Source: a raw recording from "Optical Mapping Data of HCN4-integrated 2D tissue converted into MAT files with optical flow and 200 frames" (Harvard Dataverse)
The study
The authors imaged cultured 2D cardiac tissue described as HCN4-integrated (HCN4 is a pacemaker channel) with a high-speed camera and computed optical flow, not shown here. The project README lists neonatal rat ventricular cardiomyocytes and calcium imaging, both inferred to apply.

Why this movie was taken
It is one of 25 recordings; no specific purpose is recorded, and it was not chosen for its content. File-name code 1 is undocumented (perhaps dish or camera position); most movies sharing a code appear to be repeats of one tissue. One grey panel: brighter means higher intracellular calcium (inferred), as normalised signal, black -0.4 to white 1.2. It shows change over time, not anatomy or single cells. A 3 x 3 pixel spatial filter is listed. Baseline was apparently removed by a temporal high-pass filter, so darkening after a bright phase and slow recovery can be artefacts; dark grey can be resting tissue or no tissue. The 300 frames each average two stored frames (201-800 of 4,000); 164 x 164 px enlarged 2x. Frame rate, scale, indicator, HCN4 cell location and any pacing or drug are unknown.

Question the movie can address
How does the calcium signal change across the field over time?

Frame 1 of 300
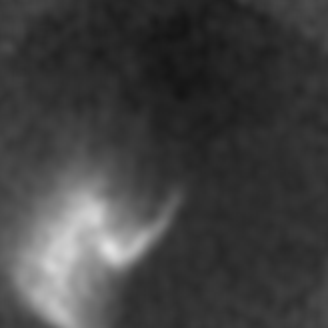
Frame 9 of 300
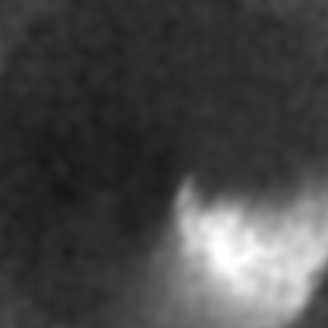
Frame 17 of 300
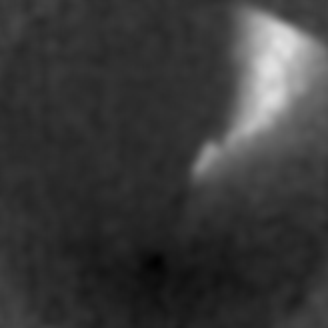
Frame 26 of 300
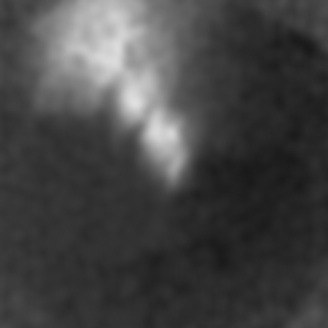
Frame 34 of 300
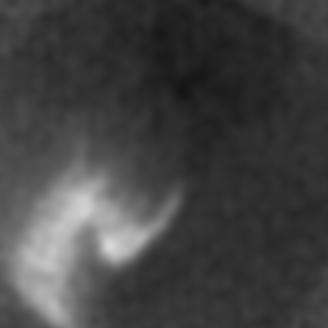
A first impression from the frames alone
The wave waits as a thin, dim streak at each end of the line, half a turn apart, then abruptly recruits a broad patch. Seen: near the line the wave narrows to a dim streak twice per turn. The upper-right streak (frames 17, 18, 52, 86, 120, 154, 188, 223, 257, 291, at successively later stages of the turn) creeps sideways by only a few percent of the field over about six frames of cycle time. A wide bright patch then occupies the area (frames 26, 60, 94). The hooked arm does much the same about half a turn later (frames 1, 34, 68, 169), followed by the large bright lobe (206, 240, 274). Known: a thin or sharply curved front supplies little current to many resting neighbours, so it can creep and then release once enough cells fire. Inference: the two pivots may take up much of the 33.5-frame period, so pivot delay as well as path length could set the rhythm. The notes describe the streaks, but not this paired wait-and-release or its possible role as the clock.

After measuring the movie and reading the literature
Heart-cell wave lingers at both turning points
A wave circling around a short line in a sheet of cultured heart cells slows to a crawl at each end of the line on every lap measured; the cause is untested, but slow conduction across the tissue's grain and close to the line would account for most of it.

The mechanism and the proposed clock could not be tested here: that needs voltage imaging, tissue structure, pacing or mild uncoupling. What can be tested is where the wave slows.

A calcium wave circles a short oblique line in this sheet of cultured heart cells once every 33.53 averaged frames. At the upper end the first reader's description holds in 9 of 9 raw cycles. The front becomes a sliver 6-7 pixels wide, about half its usual brightness, creeping at 1.1-1.25 pixels per frame; about three frames later it is more than twice as wide and about twice as bright. At the lower end the arm creeps in 8 of 8 cycles, but a broad lobe is already growing beside it, so there is no clean wait and release.

Eight pixels from the line, the two turns take 61-64% of the period on 41% of the path in 7 of 7 cycles. Recordings 1212 and 1221 also show an excess, in 8 of 8 and 9 of 9 cycles. The excess shrinks as the line is drawn longer and reverses in this recording at the longest line tried. The turns are slow, by an amount that is not firmly fixed. All three recordings may come from one tissue.

Averaging, folding and the excerpt are unlikely causes: the slow movement spans several pixels and survives without folding. Blur may contribute to the dimness, and a slow front with a brief calcium rise must look thin. The excerpt is 600 of 4,000 stored frames, so later behaviour is unknown.

Waves travel about twice as fast along the line as across it, even far away. In a simple simulated sheet, isotropic tissue, where curvature acts, showed no excess turning time; anisotropic tissue did. Anisotropy alone did not reproduce the slowing close to the line; weakly coupled strips moved the model the right way. But in the recordings speed falls near the line in both directions by similar factors, so the local slowing is not specifically transverse. I prefer anisotropy plus poor conduction near the line; curvature is a serious rival.

Comparing the 33.5- and 27.3-frame recordings favours pivots or sides depending on how the line is drawn, so the clock is not established.

The dataset record reports none of this. The nearest paper I opened attributes a long delay in a canine infarct circuit to curvature at pivot points (PMC4533242); line-shaped cores are known in cultured atrial-derived cells (PMC6004038). What is added is a per-cycle time share in a cultured sheet and one clear streak-then-patch example: a new case of a known behaviour.

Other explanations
1. Curvature or source-sink delay and release, the first reader's reading (about 35% as main cause; likely contributes near the tips). For: slow, narrow, low-amplitude front, then a wide patch in 9 of 9 cycles at the upper end; slowing near the line in all directions. Against: an isotropic model that includes curvature puts less time at the pivots than their path share. The model is generic, so not decisive.

2. Refractory tissue ahead makes the wave wait (about 5%). Against: the bright phase lasts about 4 of 33.5 frames, and the left side had fired about 22 frames before the wave reached the opposite side of the upper end. Calcium recovery is not refractoriness, so not excluded.

3. Optical or processing artefact (about 5%). Blur, the 3 x 3 filter or normalisation may dim a narrow band, and thinness largely follows from slow speed times a short transient. Against: the slow movement repeats in 9 of 9 raw cycles and covers several pixels. The high-pass filter acts in time at each pixel and is not expected to create a moving narrow front (inference).

4. Geometry alone (about 5%). A constant-speed wave around the fitted line would need about 4 frames per pivot at 8 px (inference from 2L/P, L=36), against 12.7 and 8.6. For: the 18-px-extended line removes the excess in 1210, so line definition matters.

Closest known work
PMC4533242, nearest (opened at passages): canine infarct border zone. Propagation about a pivot is slowed by convex curvature and gives a long delay (example from 50 to 160 ms, VT cycle about 200 ms). Same: pivot delay takes a large part of a circuit. Differs: double-loop circuit in infarcted heart; thickness changes; isotropy assumed, anisotropy named as open. Left as new here: a per-cycle pivot time share in a cultured sheet, and the streak-then-patch at one end.

PMC6004038 (opened at passages): HL1-6 atrial-derived monolayers, calcium mapping; cores are groups of cells connected by thin lines of block; rotation slows with core perimeter. Same: line-like core in culture. Differs: path length is proposed to set the rate; no pivot time share in passages read.

PMC11481322 (opened at passages): human atria; pivot points co-locate with heterogeneous conduction velocity. Differs: not timing of sustained re-entry.

PMC4850202 (opened at passages): review; conduction slows towards a rotor core.

PMC5874259 (opened at passages): source-sink review of re-entrant VT; mechanism only.

PMC6195347 (opened at passages): controlled cores in rat atrial monolayers; no pivot timing in passages read.

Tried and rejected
Comparing 1210 with 1221 to show that pivots explain the longer period: with fitted ends pivots differ by 6.8 frames and periods by 6.2, but with a 60-px hand-drawn line for 1210 (pivots 12.3, sides 21.3) against 1221 extended to 62 px (11.7, 15.6) the difference sits in the sides. Rejected as evidence for a clock.

Strips acting only on transverse conduction as the specific cause: speed along the line falls almost as much near the line, so narrowed to poor conduction near the line.

Recruitment counts within 25 px of each pivot: no clean single jump; mixed with passing side fronts.

First excitable-medium simulation was too short to measure; repeated longer.

Static texture as a fibre-direction proxy: weak in 1210 and 1221.

Further literature searching ended at the search limit.

